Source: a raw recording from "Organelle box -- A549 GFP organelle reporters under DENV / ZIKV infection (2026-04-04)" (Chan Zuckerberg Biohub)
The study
Live A549 human lung adenocarcinoma cells, each well carrying one GFP-tagged organelle marker, were imaged in 3D every 6 h on a spinning-disk confocal, either uninfected or with Dengue or Zika virus.

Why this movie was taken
It is one of many fields in a collection comparing organelles across the three conditions, and was not chosen for what it shows. This field is from the Zika well (C3); nine fields were filmed there with this marker, one well per condition. Fields of a well may overlap and are not independent replicates. Left: GFP-tagged NCLN, a marker for the endoplasmic reticulum, as a maximum projection that may not span the whole cell depth (reduced in size, gamma 0.7, fixed contrast; brightest parts can saturate). Right: label-free phase, one plane, same field. No channel reports which cells are infected. Five frames, at 0, 6, 12, 18 and 24 h after the first; filming began a few hours after virus was added, dose not given. Cells can move, divide or detach unseen between frames. No correction for bleaching, drift or focus. 0.352 µm per pixel.

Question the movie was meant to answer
Do the distribution and brightness of the NCLN reporter, and the cells' shape and number, change over 24 h in a virus-exposed well, and if so, when and in which cells?

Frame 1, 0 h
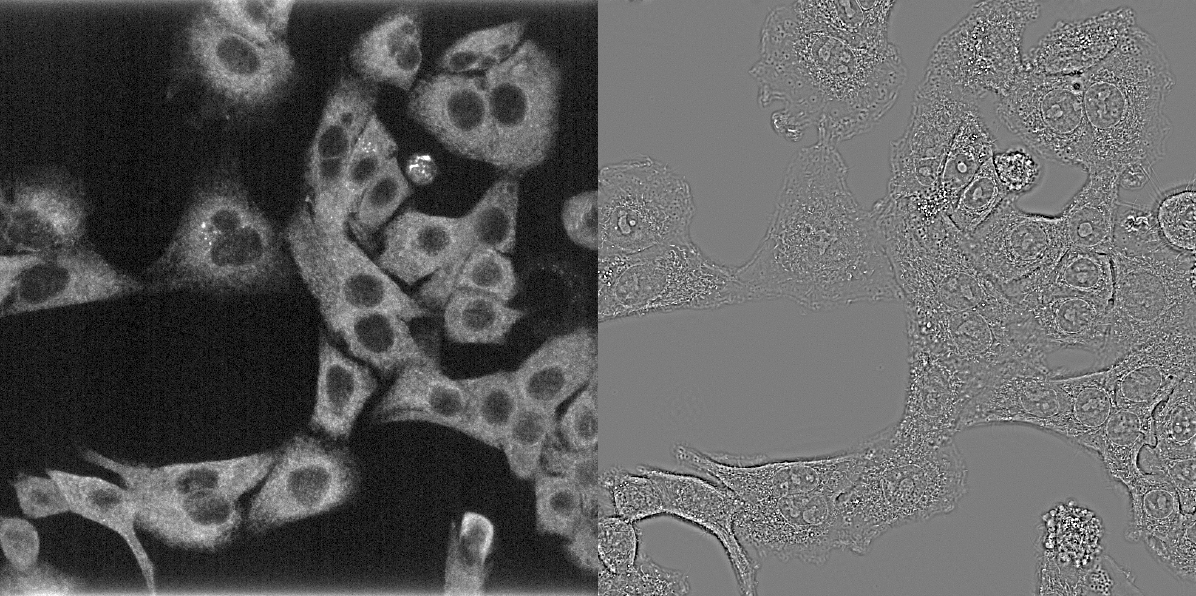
These A549 cells are lung epithelial cells growing as flat, adherent islands, and their endoplasmic reticulum (ER) is tagged through NCLN (nicalin). Nicalin is an ER membrane protein that works with NOMO and TMEM147 at the translocon, where ribosomes insert multi-spanning proteins into the membrane (PMC7505659). That makes it a fitting reporter here: in other work, Zika virus translates its polyprotein at the ER and folds ER membrane into replication compartments, often gathered beside the nucleus (PMC7708840). The experiment asks whether such remodelling, or cell death, appears over the next day.

A few hours after virus addition, most cells still have an ordinary ER. NCLN fills the cytoplasm as a fine, nearly even texture, is excluded from the nuclei, and fades into the thin spread margins that phase still shows. Expression is similar in most cells, but one broad, healthy-looking cell at the right carries only about a tenth of the typical signal, so a dark area is not always an empty one. A few cells carry bright puncta, including a large one with a lobed or multiple nucleus; these could be ER aggregates, reporter in lysosomes or autofluorescence, and uninfected wells show them too, so they do not identify infection. A small, round, granular body with intense clumps is probably dying or dead, likely too early to be Zika's work. A heavily blebbed cell lower in the field still has a nucleus-sparing ER, brightest along one rim, so it is stressed rather than clearly dead. The smooth round cell at the island's edge may be in mitosis.

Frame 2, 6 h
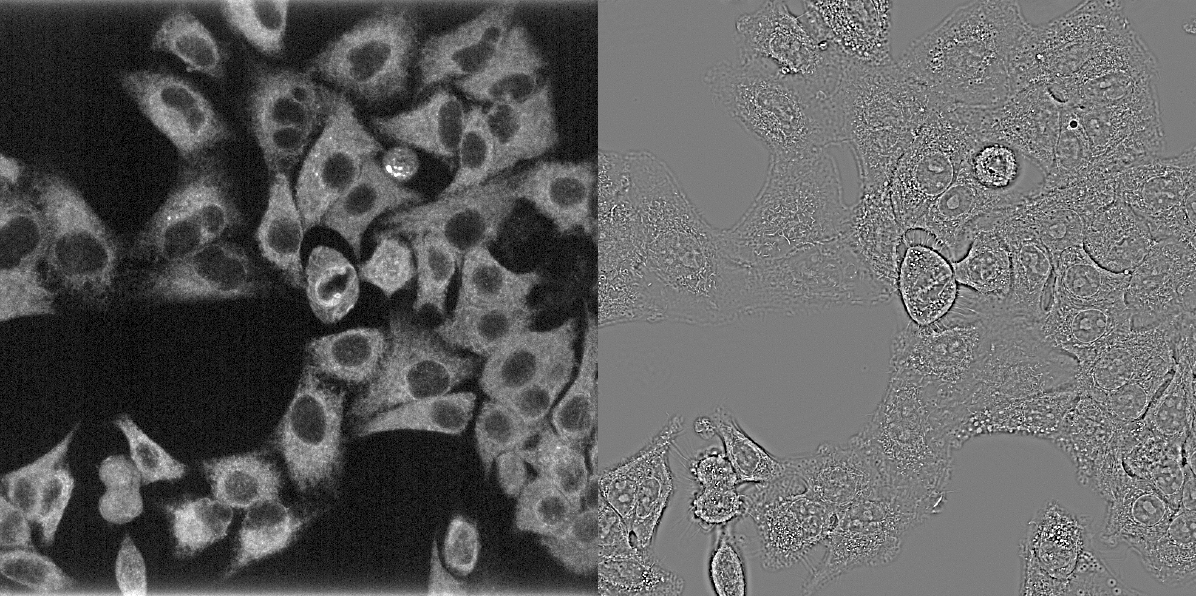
The culture is still moving and dividing, and the ER shows no shift shared across cells. NCLN remains an even, nucleus-sparing texture at similar brightness in most cells, while the islands have rearranged and spread so much that many cells cannot be matched.

The clearest exception is a cell in mitosis, almost certainly at metaphase. It has drawn in to an oval, leaving retraction fibres in phase, and a narrow bar, the chromosome plate, crosses its middle. NCLN is packed brightly around a slit-shaped dark zone along the same line, as expected because the dividing cell keeps its ER outside the spindle and chromosomes (PMC9066052). This is cell-cycle ER reorganisation and needs no virus. The joined round pair in the lower island is probably finishing division, though its surface is blebbed.

Two flat cells in the lower island have NCLN massed on one side of their nuclei, two to three times the typical cell signal. This fits early remodelling but also simple local thickness, since occasional cells in uninfected wells look lopsided too.

The granular round body persists. At the site of the blebbed cell, a nucleated cell now sits with few blebs, consistent with the same cell having calmed.

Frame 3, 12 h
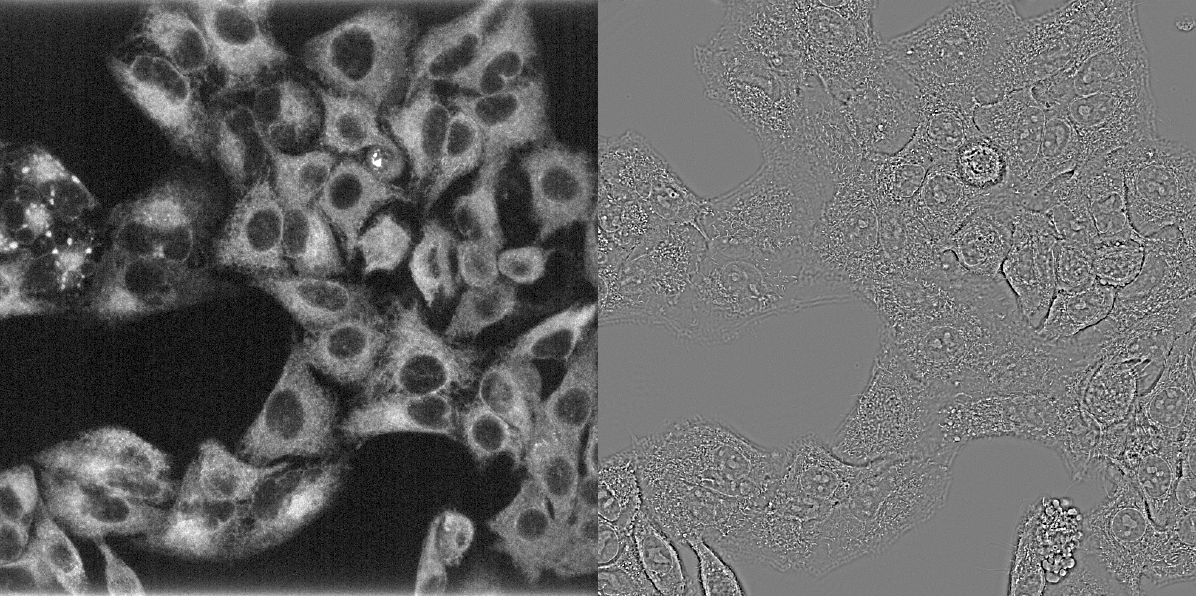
The ER has now reorganised in a subset of cells, while most keep an even texture. In several flat cells, at the left and top of the field and in the lower island, NCLN is concentrated in a patch beside the nucleus and the surrounding cytoplasm is dimmer. This is the sharpest step so far: strongly NCLN-bright regions (over 1.8 times the typical cell signal) rise from about 4% to 9% of the cell area, and few now come from rounded cells. Similar masses were in the lower island at 6 h, which strengthens remodelling over a passing shape change. Since phase shows these cells still spread, the patches are less easily explained by rounding. Gathering on one side of the nucleus is what Zika's replication membranes do in A549 cells in other work (PMC13288479), but infection is unmarked and local thickness still contributes.

A large cell or cluster at the left edge is more extreme: NCLN forms bright puncta and clumps among dark nuclei or vacuoles. It may have changed there or migrated in. In other work, Zika replication compartments begin as ER clusters at several sites before converging beside the nucleus (PMC10754076); ER aggregation, lysosomal reporter and stress also remain possible.

The metaphase cell is gone, and three flat interphase cells now lie where it and one neighbour were, as expected if it divided. The joined pair is also gone, its area now covered by spread cells. The nucleated cell at the lower edge blebs heavily again, at the same place as at 0 h, and is probably dying.

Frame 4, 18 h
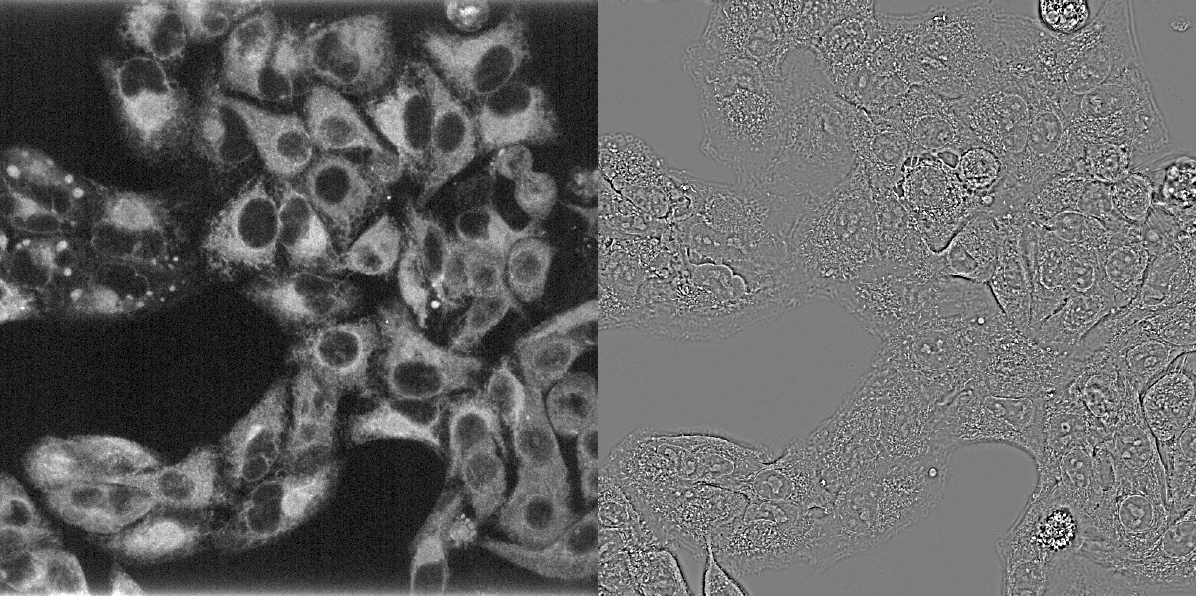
The ER masses are becoming better defined and appear in a few more cells. In the upper-left cell and one of the touching central pair, NCLN forms a distinct mass on one side of the nucleus, and the central cell's nucleus is indented around it. The masses present at 12 h have not brightened overall; their edges are sharper. Just below the pair, an elongated cell with fairly even ER at 12 h appears to have formed its own patch, and two cells at the upper right now hold their ER mostly to one side. Phase shows broad, spread cytoplasm where NCLN is now sparse, so ER has probably been drawn inward rather than the cells shrinking.

In other work with A549 cells, Zika replication membranes and altered ER collect on one side of the nucleus inside a vimentin cage (PMC13288479), which makes infection a stronger explanation, though still unproven. Neighbours keep an even perinuclear ER, as expected if infection is asynchronous.

The left-edge cells now carry rounder, more scattered NCLN bodies, perhaps ER clusters, aggregates or lysosomal reporter. Beside masses in the lower island, thin NCLN lines enclose small signal-poor compartments, probably early vacuoles.

The blebbing lower cell's area holds a compact granular remnant, supporting death, and further granular bodies sit at the top and right edges. Yet division continues: a smooth, waisted round pair at the upper right looks like a cell finishing cytokinesis. Most cells remain attached.

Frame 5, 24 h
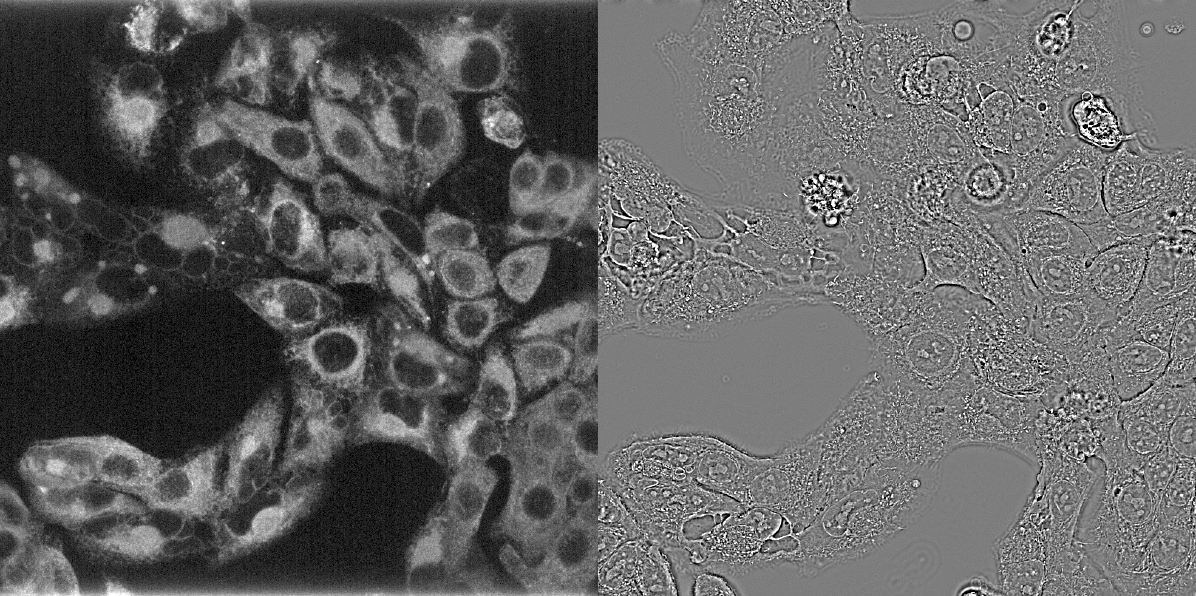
The ER changes are moving beyond condensation to extensive vacuolation in some cells. In the left-edge cells, NCLN now outlines many rounded, signal-poor compartments as thin strands, with a few smooth masses left between them, and phase shows gaps opening in their cytoplasm. Similar compartments beside the masses in the lower island have enlarged since 18 h. In other work, Zika can swell the ER into large vacuoles before a paraptosis-like death (PMC6971992). Swollen endosomes pushing ER aside would look similar, and infection remains unmarked.

The upper-left cell's mass is now rounder and more compact, and the cell below the central pair keeps its juxtanuclear patch, so these are lasting states. One of that pair can no longer be followed; a granular body with faint NCLN fragments lies nearby, possibly its remains. A shrunken, bright cell and a granular body at the upper right, a cell with collapsed, bright ER at the top left, and a granular, blebbed patch at the border of the right-hand island suggest more death. Where the waisted pair was at 18 h, two nuclei lie side by side, probably its daughters.

Many cells, especially toward the lower right, keep an even ER. Reorganisation is therefore patchy and evident from about 12 h. Typical NCLN brightness has slipped by about a sixth since 0 h, close to the drift in uninfected fields, so the change is in distribution. Three uninfected fields show no comparable masses or vacuoles, while another Zika field and a dengue field do, which favours an effect of virus exposure, though each condition is a single well.

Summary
A549 cells insert multi-spanning membrane proteins at the ER, where nicalin (NCLN) works in the translocon. In other work, Zika uses this membrane to make its polyprotein and build replication compartments, which in A549 cells gather on one side of the nucleus (PMC13288479). At 0 h, most cells carried an even, nucleus-sparing ER, with bright puncta in only a few. At 6 h, the islands had rearranged, one cell was in metaphase with its ER packed around the spindle, and NCLN was massed beside nuclei in two lower-island cells. By 12 h, several spread cells had such masses, and left-edge cells held bright clumps among dark spaces. By 18 h, a few more cells were affected; masses were better defined rather than brighter, the ER around them was sparse, one nucleus was dented, and small outlined compartments had appeared in the lower island. By 24 h, left-edge and lower-island cells contained many rounded, signal-poor compartments outlined by NCLN, and shrunken or granular bodies suggested further death. Many cells, especially toward the lower right, still had an even ER. The sequence fits asynchronous infection, but no marker shows which cells were infected.

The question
The movie answers this largely for the reporter, less for cause. NCLN distribution clearly changes in a subset: a hint at 6 h, the main step at 12 h, better-defined masses and early vacuoles at 18 h, and extensive vacuolation at 24 h, mostly in the left, top and lower cells and part of the central island. Strongly NCLN-bright regions grow from about 2% of the cell area at 0 h to 9% at 12 h and 10% at 18 and 24 h. Typical brightness falls by about a sixth over 24 h, close to the 8–16% fall in three uninfected fields, so no virus-specific brightness shift is shown; bleaching and spreading could explain it. Most cells stay spread, and the cell-covered area rises from about two-thirds to four-fifths of the field. By eye, nuclei in attached cells rise from roughly 37 to the low 50s by 18 h, then level off, with divisions visible at 6 and 18 h; entry across the field edge may contribute. A few cells bleb or fragment, most convincingly at 12–24 h. The three uninfected fields spread and fill in without comparable masses or vacuoles (bright regions 3–4% at 24 h), whereas a second Zika field and a dengue field show both (9–11%). This favours an effect of virus exposure, but with one well per condition and no infection marker it does not prove that Zika caused the change in any given cell.

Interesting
1. The ER masses become smooth and rounded, and vacuoles later appear in some of the same regions. This could mean that ER clusters converge into mature replication compartments, as seen live in other cells (PMC10754076), before the cytoplasm swells, or that the tagged ER protein stacks membranes under stress. Their absence from uninfected fields argues against the tag alone. I am confident of the shapes, not the cause. Stain for NS3, dsRNA and endogenous ER proteins, and add electron microscopy.

2. Affected cells often lie together, as at the left edge. This could reflect local viral spread, sister cells sharing an infection, or fusion; chance is possible. Confidence is low to moderate. Map viral antigen with a membrane marker, image more often, and block spread with neutralising antibody.

3. The granular round body present from 0 h keeps saturated NCLN clumps to 12 h and loses them by 18 h, although a similar body remains in phase. Pressed among neighbours at 12 h, it may be a corpse being engulfed and digested, or simply out of the fluorescence range. Confidence is low. Test with full-depth stacks and membrane and lysosome markers.

